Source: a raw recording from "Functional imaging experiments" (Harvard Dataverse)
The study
Two-photon imaging of one mushroom body output neuron type (MBON03, MBON04 or MBON22) in 27 head-fixed adult female Drosophila on an air-supported ball, single- or group-housed. Each has five 5-minute trials: alone, before, during, 1 h after and 2 h after a second fly enters the arena; the alone trial is the control.

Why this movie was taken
It is epoch 5 of 5 for one fly, group-housed (inferred from the label "gro"), with the second fly still present. MBON22 (MBON-calyx) neurites express GCaMP6s and tdTomato. Three panels show one field: top, GCaMP6s (green, calcium); middle, dF/F, black (0 or less) through purple and orange to pale yellow (1 or more), F0 being each pixel's 20th percentile, with dim pixels damped; bottom, tdTomato (magenta, calcium-insensitive). Single plane, 0.386 µm/pixel, orientation unknown. 300 frames 1.00 s apart (0 to 300.6 s), each a mean of 8 raw frames, rigidly aligned on tdTomato and smoothed; edges exposed by alignment are filled by reflection. Contrast is set per movie. Focal drift, deformation and bleaching are uncorrected, so changes shared with tdTomato may not be calcium. No timed stimulus; walking and encounters are not shown. The authors excluded the first minute because scan onset appeared to affect fluorescence.

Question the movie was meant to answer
Does calcium in MBON22 neurites change during this trial, where and when, and is any change independent of tdTomato?

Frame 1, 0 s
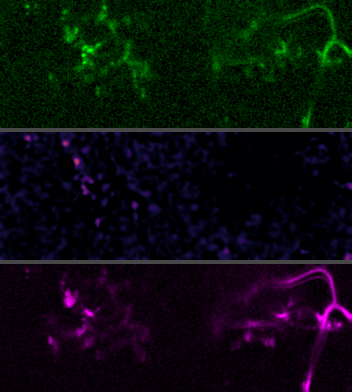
MBON22 is an atypical mushroom body output neuron. In other work its dendrites lie in the calyx, where projection neurons deliver odour information to Kenyon cells, and also in the pedunculus and lateral horn, while its terminals reach the crepine on both sides (PMC4273437). Depolarisation admits calcium through voltage-gated channels, and at inputs perhaps through receptors, so GCaMP6s brightens over about a second; tdTomato reports only neurite content and position. This trial asks whether that activity varies 2 h after a second fly arrived, with no timed stimulus to align it to.

The plane cuts two groups of neurites: smooth, thick ones that arch and fork, with finer twigs beside them, and, across a gap, a cluster of patchy, varicose branches. The plane alone cannot show which are dendrites and which are terminals.

The neuron starts quiet. The thick neurites and twigs sit near or below their own F0 although their tdTomato is bright, so their GCaMP6s is near its low range for the trial. A few upper varicosities are raised to about half of full scale, but their tdTomato is also well above its usual level, so this is more probably neurite in focus than local calcium. The cluster's branch point and lower arm are strong in GCaMP6s and faint in tdTomato, unlike the thick neurites, so expression, resting calcium or cell identity may differ there. Scan onset could also affect this first frame.

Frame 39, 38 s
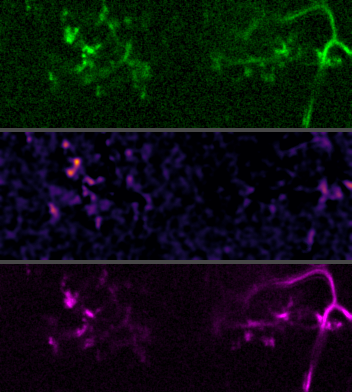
MBON22 probably gains calcium through most of its arbor soon after imaging begins. Measured against tdTomato, GCaMP6s in the fork and arch rises by about 70%, mostly between 10 and 25 s, and then holds to 38 s. The upper varicosities gain about 80% and the fine twigs about 35%, while tdTomato in the fork ends near where it started. The dF/F hardly shows this in the thick neurites, because they begin so far below their own F0. A rise shared by distant branches suggests a common depolarisation or recovery from suppression. The cluster's branch point shows no such gain, so a uniform change in detection is unlikely.

The cause is not shown. All of this lies in the excluded first minute, so a response to the onset of scanning is a serious alternative, although the same fly's alone trial has no comparable climb.

The briefer jumps at about 13, 30 and 35 s are a different matter. Each time the upper varicosities and shaft brighten most in dF/F, but the shaft's tdTomato also rises, to two or three times its earlier level, and a lower cluster branch appears with it. Tissue movement therefore explains most of those peaks, and by 38 s the pattern has relaxed.

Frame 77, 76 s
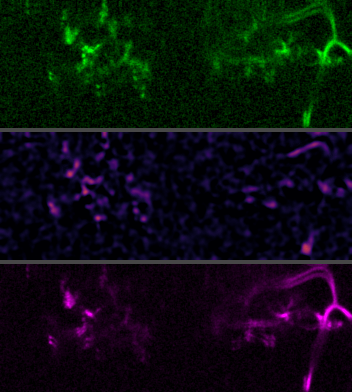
MBON22 probably has a second shared calcium rise, between about 49 and 54 s. Relative to tdTomato, GCaMP6s in the fork gains about a third, and the arch, descending limb and outer fork arm gain with it; the upper varicosities and twigs rise too. The fork's tdTomato stays within about 10%, so the arch's brightening at 51 to 57 s is better explained by calcium than by focus. Spread across the thick neurites suggests a common depolarisation.

The level dips at 57 s, recovers by 62 s and holds to about 70 s. It then falls by roughly a quarter by 76 s in the fork, arch and outer arm, a pace that leaves time for calcium clearance plus GCaMP6s decay. The upper varicosities change little in this fall, so calcium may clear differently in fine and thick branches, or fresh input may hold them up.

The striking dF/F peak at 70 s is mostly movement. The upper varicosities reach the top of the scale and the shaft lights up, but the shaft's tdTomato roughly doubles within three seconds and the varicosities' tdTomato rises as well. Their GCaMP6s relative to tdTomato does not increase, so no extra depolarisation is needed at that moment.

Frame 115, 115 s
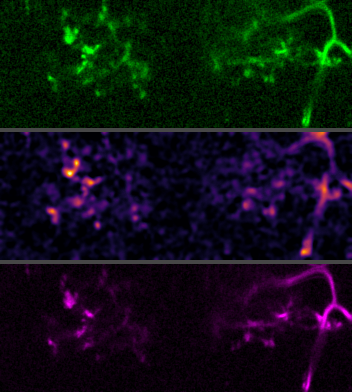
MBON22 probably stays at a low level until about 92 s and then has two moderate calcium rises, near 97 s and 115 s. Relative to tdTomato, GCaMP6s in the fork, arch and descending limb gains about 20 to 25% each time and falls back by 103 to 109 s in between. The fork's tdTomato stays nearly constant, so the thick neurites give good evidence here. Such irregular returns without a timed stimulus would suit fluctuating input or state-dependent drive, and two events cannot give a rhythm.

The upper varicosities join both rises. In the first they are already up at 93 to 94 s, while the fork is still low and peaks about three seconds later. Fine branches, with their large surface for their volume, could fill with calcium faster than thick neurites, or local input could arrive there first.

Movement adds to the dF/F. The modest brightening at 82 s is mainly focal, because shaft tdTomato rises with it and GCaMP6s relative to tdTomato does not. At 96 s and 115 s the shaft and varicosities are also partly better in focus, which exaggerates the peaks. The shaft's far end stays raised but lies near the alignment-filled edge.

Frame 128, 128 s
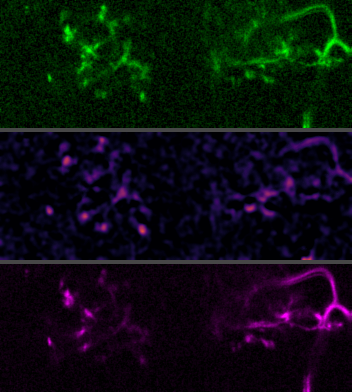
MBON22 probably comes down from the 115 s rise in two steps. The upper varicosities lose nearly a fifth of their GCaMP6s relative to tdTomato by 117 s, while the arch and fork hold their level to about 124 s. The thick neurites then fall by about an eighth by 126 s, when the fork's tdTomato is little changed. Calcium clearing sooner from small varicosities than from thick neurites could explain this order, as could input ending earlier in the fine branches. Twigs look doubled in tdTomato at 121 and 126 s and compact at 124 s, so tissue movement adds to the apparent flicker between those samples.

At 128 s the neuron is near its lower level, but the pattern in view changes: a branch point and lower varicosities in the cluster, and fine twigs beside the fork, are modestly raised while the fork and shaft are dark. Local input could do this, but tdTomato rises in those same places, the upper shaft is lost and a thin neurite running to the fork sharpens, so a focal shift is the likelier main cause. The shaft's far end, raised until 126 s, dims with it, which weakens any reading of sustained calcium there.

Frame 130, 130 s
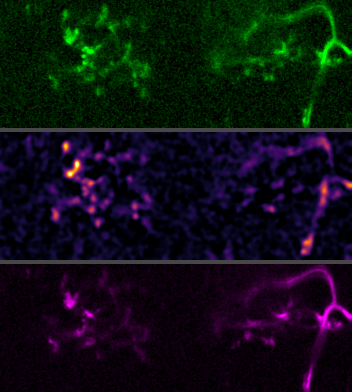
MBON22 probably changes little here; a sudden movement brings other parts of it into focus. Between 129 and 130 s the familiar upper varicosities come close to the top of the dF/F scale and the shaft lights up. However, the shaft's tdTomato nearly doubles in the same second and the varicosities' tdTomato rises by about a third. Their GCaMP6s relative to tdTomato stays the same, so the jump does not require more calcium.

A small shared rise may still be hidden underneath. The fork, arch and twigs gain up to about 10% relative to tdTomato, even though twigs dim in dF/F as they leave the plane. That is close to the scatter between neighbouring samples, so a weak depolarisation is possible but not established.

The rest of the view fits displacement. In tdTomato the arch separates into strands and several twigs look doubled at 129 s; by 130 s the arch is one band, the upper shaft has returned and the thin neurite to the fork has faded.

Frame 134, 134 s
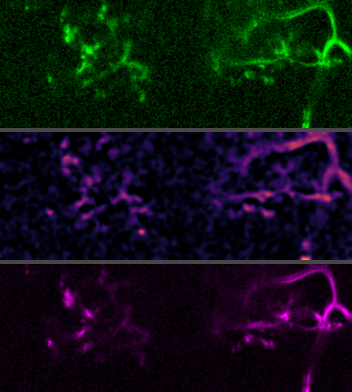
MBON22 probably gains calcium in its thick neurites from 130 to 134 s, although the bright spots in view fade. Relative to tdTomato, GCaMP6s in the fork, arch and descending limb climbs by roughly 10 to 17% over these four seconds, and the outer fork arm climbs too. A gradual rise shared by connected branches suits a modest depolarisation, and it is slow enough for GCaMP6s to follow.

The upper varicosities do not join: relative to tdTomato they slip slightly after 131 s. They may have peaked first, or the thick branches may be driven more strongly here. Their dF/F falls at 131 to 132 s and again at 134 s mainly because tdTomato falls as well, so those losses are largely focal. The brief return of the shaft at 133 s also comes with its tdTomato.

At 134 s the tissue settles at another depth, as at 128 s: the upper shaft nearly vanishes and the thin neurite and twigs sharpen. The fork and arch are raised in this view but were not at 128 s, which supports calcium there, whereas the raised branch point in the cluster is more probably in better focus.

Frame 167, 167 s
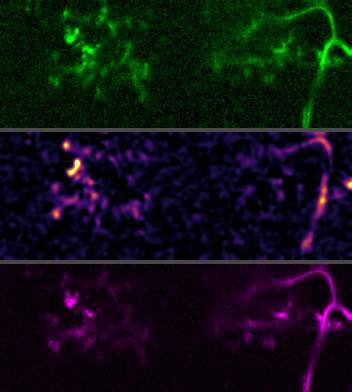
MBON22 probably keeps its raised thick-neurite calcium until about 146 s and then settles to a lower level by 154 to 157 s. Relative to tdTomato, GCaMP6s in the fork falls by about a sixth over those ten seconds and the upper varicosities fall too, while the fork's tdTomato barely changes. So slow a decline is longer than GCaMP6s decay alone and suggests drive that weakens gradually. The arch has meanwhile shifted toward the alignment-filled edge.

The neuron stays low to about 163 s and begins to climb again by 167 s, when the fork, arch and outer arm are up by about a tenth relative to tdTomato.

The conspicuous dF/F patterns at 145 and 167 s are mostly movement. Both show bright upper varicosities and shaft, and in both the shaft's tdTomato is about one and a half to two times its neighbours while the thin neurite is lost. The fork looks dark at 167 s because its tdTomato has also dropped, so it has partly left the plane, and its darkness is not evidence against a shared depolarisation.

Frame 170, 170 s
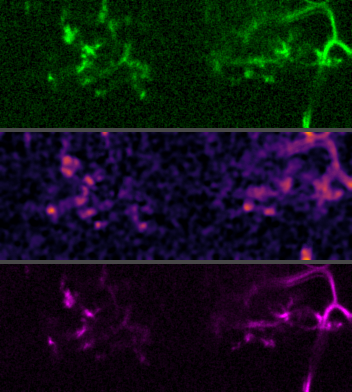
MBON22 probably builds a shared calcium rise from 167 to 170 s, although the brightest spots fade in dF/F. Relative to tdTomato, GCaMP6s gains about 30% in the upper varicosities, about 20% in the twigs and roughly 10% in the fork, descending limb and arch. Branches on both sides of the gap rise together over three seconds, as expected from a common depolarisation, with the fine branches leading in size, perhaps because they have more surface for their volume or more input.

The upper varicosities' dF/F drops from the top of the scale only because the tissue is moving back: their tdTomato falls by about a fifth while their GCaMP6s holds or rises. The loss of the shaft is focal in the same way, and the cluster's branch point brightens because it re-enters the plane.

The fork is the clearest case. Its dF/F rises through 168 to 170 s along with its short side branch. Its tdTomato recovers between 167 and 168 s, so part of the first step is focal, but afterwards its GCaMP6s keeps the gain.

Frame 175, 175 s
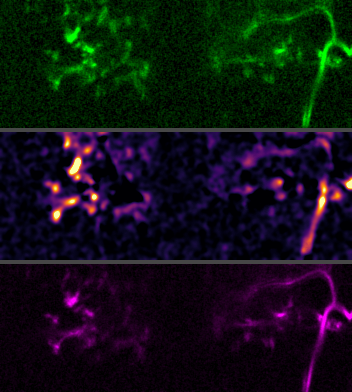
MBON22 probably reaches its highest shared calcium level so far, at about 172 to 174 s. Relative to tdTomato, GCaMP6s in the fork and outer arm gains about 15% more between 170 and 174 s while their tdTomato is steady or falling. The upper varicosities and twigs also stay high, and the lower twigs beside the fork with them. This common rise suits a depolarisation lasting several seconds. The thin neurite and looping twigs exceed half scale from 172 s; their tdTomato sharpens too, so some of that is focus, but they gain more GCaMP6s than tdTomato.

At 175 s the upper varicosity, a lower cluster branch and the shaft reach or approach the top of the dF/F scale within one second. tdTomato changes just as abruptly: the lower branch doubles, the shaft rises about fourfold, the upper varicosity is reshaped and the loop disappears. The cluster's former branch point falls below F0 and the fork darkens, each with its own loss of tdTomato. Displacement therefore explains the jump itself, but it lands on top of a calcium elevation that was already present.

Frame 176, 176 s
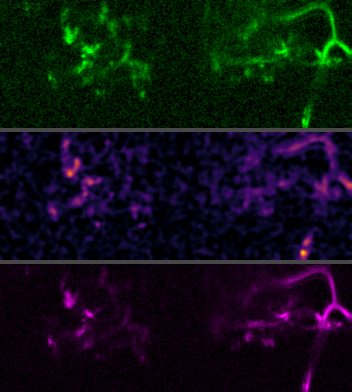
MBON22 probably still carries a shared calcium elevation as its usual depth returns, somewhat lower than just before the jump. Relative to tdTomato, GCaMP6s in the fork and upper varicosities at 176 s is about 10 to 15% above its usual level for the trial, and the twigs and arch are similar. That is a drop of around an eighth or more from 174 s, a pace that fits calcium clearance plus GCaMP6s decay over two seconds.

Most of the 175 s pattern collapses within one second for another reason. The lower cluster branch and the upper shaft lose their dF/F and most of their tdTomato together, so those losses are focal. The branch point that had fallen below F0 recovers as its neighbourhood re-enters the plane.

The arch, fork arms and middle varicosities are only weakly to moderately raised once back in focus. The neuron-wide rise is therefore modest in size, and the full-scale values a second earlier came mainly from displacement. The shaft's far end is still raised but lies near the alignment-filled edge.

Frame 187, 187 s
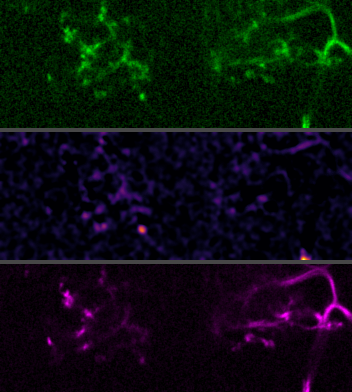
MBON22 probably loses its shared calcium elevation gradually, over about ten seconds. Relative to tdTomato, GCaMP6s in the fork stays high to 178 s, then declines through 181, 183 and 185 s, and by 187 s is about a quarter below its 176 s level. The arch, descending limb, twigs and upper varicosities end similarly low, the varicosities dropping most sharply at the end. The fork's tdTomato stays bright throughout, so this is good evidence for calcium. The fall is slower than GCaMP6s decay, which suggests that drive to the whole neuron is being withdrawn rather than simply ending.

Movement has not stopped. At 185 s patchy rises in the arch and upper varicosity coincide with the arch splitting into strands in tdTomato, and are probably mainly focal. At 187 s one lower varicosity stands out alone at over half scale while the rest of the neuron is quiet; its tdTomato rises with it, so focus is the likelier cause. The shaft's far end now lies in or beside edge fill, so its persistent signal cannot be read as activity.

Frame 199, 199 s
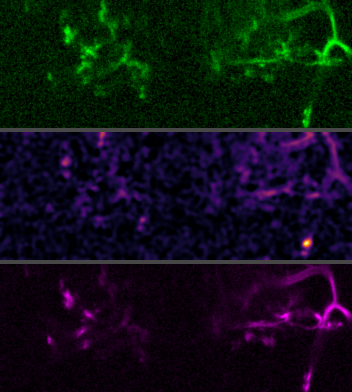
MBON22 probably recovers from its low point at 187 s in two steps. Relative to tdTomato, GCaMP6s in the fork, arch, twigs and upper varicosities rises by about 15 to 20% by 191 s. The upper varicosities and twigs complete their recovery by about 195 s, while the fork and arch pause and then gain a further 15% or so by 197 to 199 s. The fork's tdTomato keeps nearly the same brightness, which favours calcium. A returning shared drive would explain the recovery, with fine branches again reaching their level before the thick ones.

The brief brightening of the twigs beside the fork at 189 s is mainly focal, since their tdTomato sharpens with it. At 199 s the fork, descending limb and thin neurite remain moderately raised; the arch is less certain, because it broadens in tdTomato and meets the edge fill, while faint dF/F also rises between neurites.

The lone varicosity of 187 s has largely faded, so it was not sustained activity. The shaft's far end reaches full scale at 199 s, but its tdTomato extends further into view with it, so displacement probably dominates.

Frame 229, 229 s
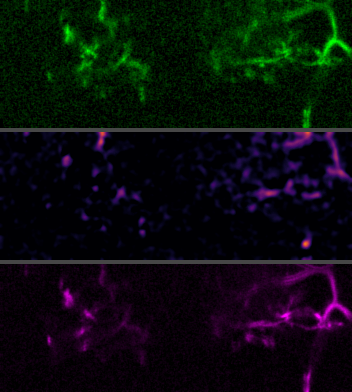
MBON22 probably holds a steady, moderate calcium level for about 25 s and then rises modestly at 225 to 228 s. Relative to tdTomato, GCaMP6s in the fork wavers by only a few per cent through 224 s. It then gains about 10 to 15% with the descending limb, arch and outer arm, peaking at 226 s, and the upper varicosities and twigs join. The fork's tdTomato is steady, so a weak shared depolarisation is plausible. By 229 s the varicosities and twigs have dropped back while the thick neurites remain raised, so calcium may clear sooner from the fine branches.

The varicose cluster's other changes do not follow as a unit. Lower spots are raised at 219 s but upper ones at 224 s, and none is sustained; the arch's tdTomato also changes from two strands to a more merged band, so depth probably contributes.

By 229 s diffuse signal has dropped in both reporters even where no neurite is visible, which is not an MBON22 signal. The arch, descending limb, outer arm and thin neurite remain raised against it. The shaft's far end still varies with its position at the edge.

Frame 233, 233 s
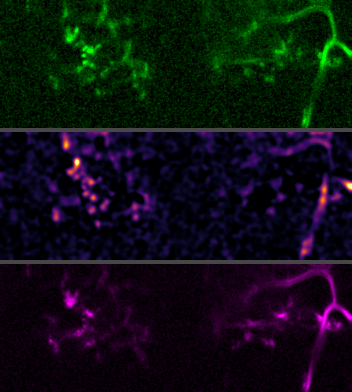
MBON22 probably lets its modest thick-neurite calcium fade from 229 to 232 s, and is then abruptly sampled at another depth. The fork and its outer arm dim in dF/F over those three seconds while their tdTomato stays bright and similarly shaped, which fits slow calcium clearance. The thin neurite and twig loop stay weakly to moderately raised, but their tdTomato is in sharp view throughout, so focus may set that level.

At 233 s the upper varicosities, shaft and outer fork arm jump to well over half scale within one second, some reaching the top. tdTomato gains the whole shaft, reshapes the upper varicosity into lobes and loses the loop, while the thin neurite's dF/F falls below F0. The fork's centre stays dark and the arch is only weakly raised. This repeats the 175 s pattern, so displacement probably dominates; extra calcium in the varicosities remains possible, but a strong neuron-wide depolarisation is poorly supported.

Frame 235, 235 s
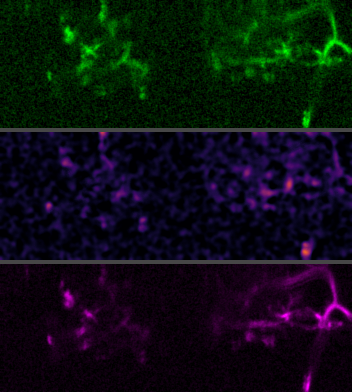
MBON22 probably sits at a middle calcium level here, and the return of its usual depth shows that the 233 s pattern was not a large calcium event. Between 233 and 234 s the upper varicosities and outer fork arm fall from near the top of the dF/F scale to weak levels. Calcium clearance plus GCaMP6s decay should have left a clear tail after a strong shared depolarisation. In tdTomato the upper shaft fades over the same second, and the thin neurite and twig loop sharpen, so tissue moving back accounts for the loss.

Underneath that, the neuron changes only slightly. GCaMP6s in the fork keeps the same level relative to tdTomato from 233 to 235 s, so its dimming in dF/F is not good evidence for clearance. The twigs and upper varicosities gain about 10% or more relative to tdTomato by 235 s, when twigs beside the fork reach about half scale. A small rise of calcium in the fine branches would fit, although the view is still settling and three samples cannot establish it.

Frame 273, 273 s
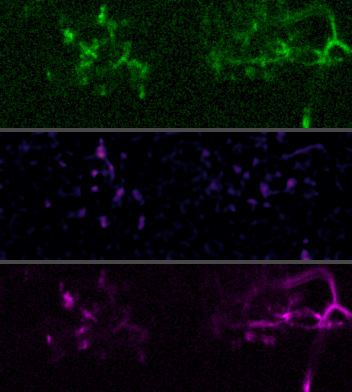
MBON22 probably holds a moderate, shared calcium level from about 236 to 265 s and then drops to a clearly quieter state by 272 to 273 s. Relative to tdTomato, GCaMP6s falls by about a quarter in the fork, arch, twigs and upper varicosities together, over roughly seven seconds, while the fork's tdTomato stays level. The cluster's branch point does not fall, so a general dimming of GCaMP6s is unlikely. Loss of a sustained, shared drive explains this better than recovery from one brief depolarisation.

Matched views agree. At 254 and 273 s tdTomato shows a similar two-stranded arch, sharp twig loop and bright fork, and diffuse dF/F is low in both, yet the twigs and fork are clearly raised only at 254 s. The twigs' half-scale dF/F before the drop therefore includes calcium, although their gradual sharpening in tdTomato inflates it.

A brief excursion near 243 s is focal: the twig loop's tdTomato roughly doubles as the twigs flare in dF/F, and the fork darkens because it leaves the plane. The arch's strong rise at 248 s meets the edge fill and is unreliable.

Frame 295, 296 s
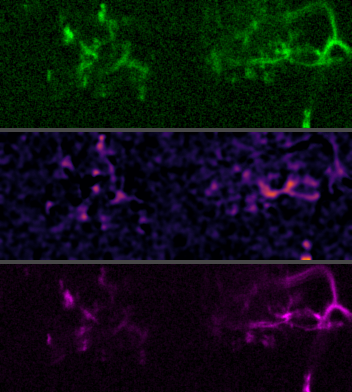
MBON22 probably regains its moderate calcium level within about seven seconds of the 273 s low, and then keeps it to about 295 s. Relative to tdTomato, GCaMP6s in the fork rises by about a quarter by 280 s, and the arch, twigs and upper varicosities recover with it. The lull was therefore not a lasting switch-off, and shared recovery again points to a drive reaching the whole neuron.

The apparent swings that follow are mostly depth. At 289 s the twigs and thin neurite are strong in dF/F, but the twig loop's tdTomato is about twice its usual level and the fork's has dropped, so the neuron has briefly been sampled elsewhere. GCaMP6s relative to tdTomato does not rise in the twigs at that moment. By 292 s the twigs dim and the arch and fork limbs brighten as tdTomato moves back, and relative to tdTomato all of them stay at the same raised level, so this is not a second lull.

At 296 s the twigs are at over half scale while the whole field is also raised; some calcium is plausible there, with the thick neurites starting to decline. The shaft's far end remains unreliable.

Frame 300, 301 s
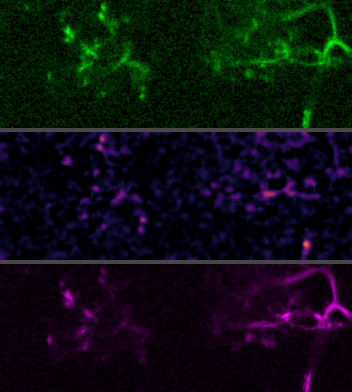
MBON22 probably ends the trial with a small calcium decline in its thick neurites. Relative to tdTomato, GCaMP6s in the fork falls by nearly a fifth from 295 to 299 s, with the arch and descending limb, and then partly recovers by 301 s. The fork's tdTomato does not change, and a fall over three to four seconds suits calcium clearance plus GCaMP6s decay.

The fine twigs and thin neurite beside the fork also dim in dF/F, from over half of full scale at 297 s to a weak or moderate level. Much of that is not calcium: the twig loop's tdTomato falls at the same time and diffuse signal drops as well, so relative to tdTomato the twigs lose only a few per cent. The upper varicosities lose about a tenth.

Different spots in the cluster, at the upper edge and on a lower branch, are modestly raised at 301 s; local calcium or slight tissue movement could explain them. The shaft's far end still flickers beside the edge.

Across the trial the largest jumps track tdTomato, but slower, smaller changes shared by the fork, arch, twigs and upper varicosities do not. None can be tied to the second fly.

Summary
MBON22 is an atypical mushroom body output neuron with dendrites in the calyx, pedunculus and lateral horn and terminals in the crepine (PMC4273437). This plane samples thick, forked neurites with fine twigs, and a separate varicose cluster; their polarity is unknown.

The neuron starts quiet. Relative to tdTomato, GCaMP6s in the fork more than doubles during the first minute, mostly at 10 to 25 s and 49 to 54 s. It then fluctuates by about 10 to 25% in the fork, arch, twigs and upper varicosities together: high to 70 s, low by 76 s, raised near 97, 115 and 134 to 146 s, and highest at 172 to 174 s. A slow fall to 187 s, a long moderate level with a small peak at 226 s, a drop by 273 s, recovery by 280 s and a final small decline follow.

Most sudden dF/F jumps, at 13, 30, 35, 70, 130, 175, 233, 243 and 289 s, are movement in depth, because tdTomato changes with them.

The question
Yes, in part. Calcium in MBON22 probably changes during this trial, independently of tdTomato, as slow and modest fluctuations lasting seconds to tens of seconds. The best cases are the rise at 167 to 174 s with its fall to 187 s, and the fall and recovery around 273 s, both with steady fork tdTomato. The one-second peaks are mostly not calcium, and a strong, brief neuron-wide event is not established. The first-minute climb is the largest change but lies in the period the authors excluded.

Fluctuations of similar size occur in the same fly's alone trial, so nothing here ties them to the second fly. Behaviour was not shown, and one fly cannot settle it.

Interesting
1. The fork, arch, twigs, upper varicosities and lower-left branches share these fluctuations, across a gap between them. The cluster's branch point and lower arm, strong in GCaMP6s and faint in tdTomato, do not, and the same split appears in the alone and 1 h trials. They may belong to another labelled cell, or to a branch with separate calcium. The split is clear, its cause a guess. Single-cell labelling would test it.

2. Fine branches tend to change sooner and more briefly than thick neurites, as near 94, 117 and 229 s. Greater surface for volume, or local input, could explain this. My confidence is moderate at one sample per second. Faster volumetric imaging would test it.

3. The first-minute climb is absent in the alone trial and shorter at 1 h. Scanning light, recovery from suppression or the fly's state could cause it. In other work walking raises activity across the fly brain (PMC10168698). Repeated scan onsets with body video would separate these.

4. The dF/F emphasis moves from upper varicosities early to twigs late. tdTomato shifts the same way, so slow depth drift is the likely cause, not a change of compartment.

